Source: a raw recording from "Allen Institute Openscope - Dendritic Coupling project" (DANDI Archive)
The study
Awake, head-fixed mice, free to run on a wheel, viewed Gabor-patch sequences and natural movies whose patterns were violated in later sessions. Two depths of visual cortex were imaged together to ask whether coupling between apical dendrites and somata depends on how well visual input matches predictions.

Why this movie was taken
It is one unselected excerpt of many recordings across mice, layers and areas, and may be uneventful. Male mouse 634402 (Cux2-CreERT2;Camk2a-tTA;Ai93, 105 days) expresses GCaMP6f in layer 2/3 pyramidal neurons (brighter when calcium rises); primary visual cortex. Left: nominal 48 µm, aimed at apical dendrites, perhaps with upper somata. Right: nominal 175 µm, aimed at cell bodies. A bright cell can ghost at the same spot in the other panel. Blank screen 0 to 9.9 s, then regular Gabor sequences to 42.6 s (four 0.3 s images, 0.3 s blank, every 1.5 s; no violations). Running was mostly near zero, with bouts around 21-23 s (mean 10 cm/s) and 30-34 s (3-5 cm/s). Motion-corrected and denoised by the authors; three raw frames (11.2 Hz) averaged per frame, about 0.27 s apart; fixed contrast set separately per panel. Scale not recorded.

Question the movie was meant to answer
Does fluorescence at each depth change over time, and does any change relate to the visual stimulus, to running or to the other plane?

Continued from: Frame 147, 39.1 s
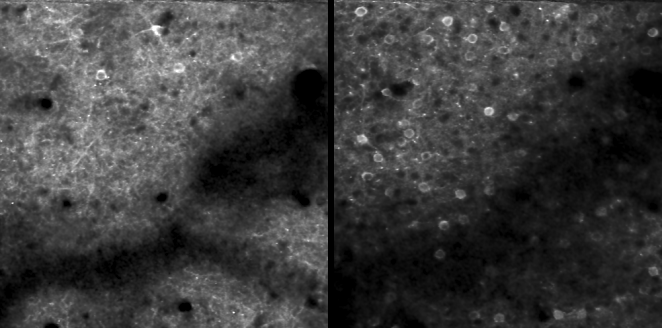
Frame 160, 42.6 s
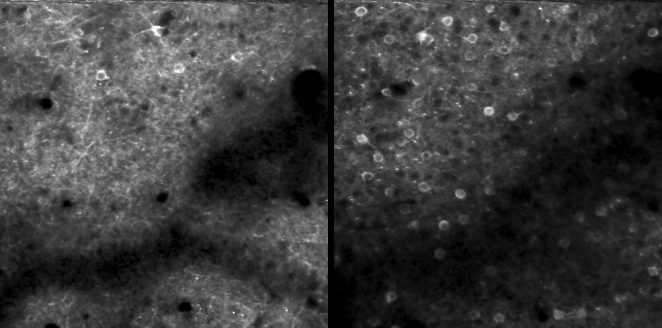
Layer 2/3 leaves its lull as widely separated deep neurons burst one after another. A soma at the lateral edge of the lower vessel shadow rises first, from 40.4 to 40.7 s. An upper soma follows, saturated by 41.2 s with short proximal processes visible, and a second shadow soma is clearly bright by 41.5 s. All three are dimming by 42.6 s, as calcium clears. The first two cells bursting in the same order, about half a second apart, also happened at 20.6 to 21.4 s, suggesting a common input or a shared recurrent circuit, although two repeats could be chance. Both were well up before the nominal 41.4 s onset, so that sequence did not drive them. Late responses to the preceding images remain possible; running is near zero.

The soma-like superficial spot matching the upper cell is probably a ghost. Short superficial segments flash at 39.6 to 40.2 s, and a curved process near the deep plane's edge lights at 40.2 to 40.7 s, with a matching superficial segment that may be its ghost. They have no clear partner.

Overall, both depths show sparse, shifting activity in which the same cells and dendrites recur, with no reliable dependence on Gabor sequences or running and no proven soma-dendrite pair.

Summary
Layer 2/3 pyramidal neurons combine feedforward input near their somata with feedback reaching the apical tuft. GCaMP6f reports calcium from spikes or dendritic events. Throughout the movie, a few neurons burst briefly while most stay steady, and many bursts come from cells that had already fired. Under the blank screen, a superficial arbor brightens at 1.6-2.1 s and a deep soma saturates from 3.5 to about 5 s before clearing. After Gabor onset, different deep cells burst in turn (10.4-16.3 s), and three become active nearly together at 18.2 s. Around the first run, two deep somata saturate by 21.4 s, a third, central soma at 22.2-23.8 s, and the same superficial arbor lights again at 21.7-21.9 s, then more weakly at 26.2 s. Several somata flare between 28.9 and 29.7 s. At 31.6-31.9 s dendrites in the somatic plane brighten widely and the surrounding felt rises about 4-7% in both planes. A lull follows from 33.7 s, broken by small events, until three cells burst at 40.7-41.5 s.

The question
Partly answered. Fluorescence clearly changes at both depths, in somata (4.0, 12.0, 21.4 s) and in dendrites (1.9, 21.9, 31.9 s). No consistent relation to the Gabor sequences appears: brightening events in the somatic plane are about as frequent under the blank screen (2.4 per second) as during Gabors (3.0), show no preferred phase of the 1.5 s cycle (Rayleigh p about 0.5), and become rare through several sequences after 33.7 s. Locking of a minority of events would be missed. Running coincides with strong events at 21.7-22.8 and 31.6-31.9 s, but the first bursts began before the bout, similar events occur at rest, and two bouts are too few. Coupling is unresolved. Soma-shaped superficial matches (12.0 s) are probably ghosts. The broken line at 12.0 s peaks after its candidate soma and stays dark when that soma bursts again at 22.2 s, so it is probably not that cell's branch. The field-edge branches at 31.9 s later diverge from the deep dendrites.

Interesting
1. A few neurons burst repeatedly, with and without Gabors. The central soma fires at 2.1, 12.0, 18.2-19.0 and 22.2 s; another at 4.0, 10.7 and 31.6 s. A lateral-edge soma and an upper soma fire in the same order, half a second apart, at 20.6-21.4 and 40.7-41.2 s. These cells may be unusually excitable or connected. Recurrence is fairly certain, its cause is not. Longer recordings, plus targeted patching, would test this.

2. One superficial arbor fires three times (1.9, 21.9, 26.2 s), at rest and during running, and a lateral-edge body follows the first two events by about 0.3 s. Half a second after the second peak its thin branches keep about a quarter of their rise but its junction three quarters. Thin dendrites may clear calcium faster because of their high surface-to-volume ratio, or calcium entry may end there first. The recurrence and the difference are clear. Faster imaging of branches with known calibre, and tracing to the soma, would separate the explanations.

3. Dendrites in the somatic plane light widely at 31.6-31.9 s while the ring-shaped soma among them stays steady and the felt brightens across both planes. The dendrites probably belong to a neuron with its soma elsewhere, firing backpropagating spikes, but a dendritic calcium event is possible. The diffuse rise may reflect a shared change of state during slow running, or partly a focus shift. I am confident of the events, not their origin. Sparse labelling, a volume reconstruction and pupil recording could decide.

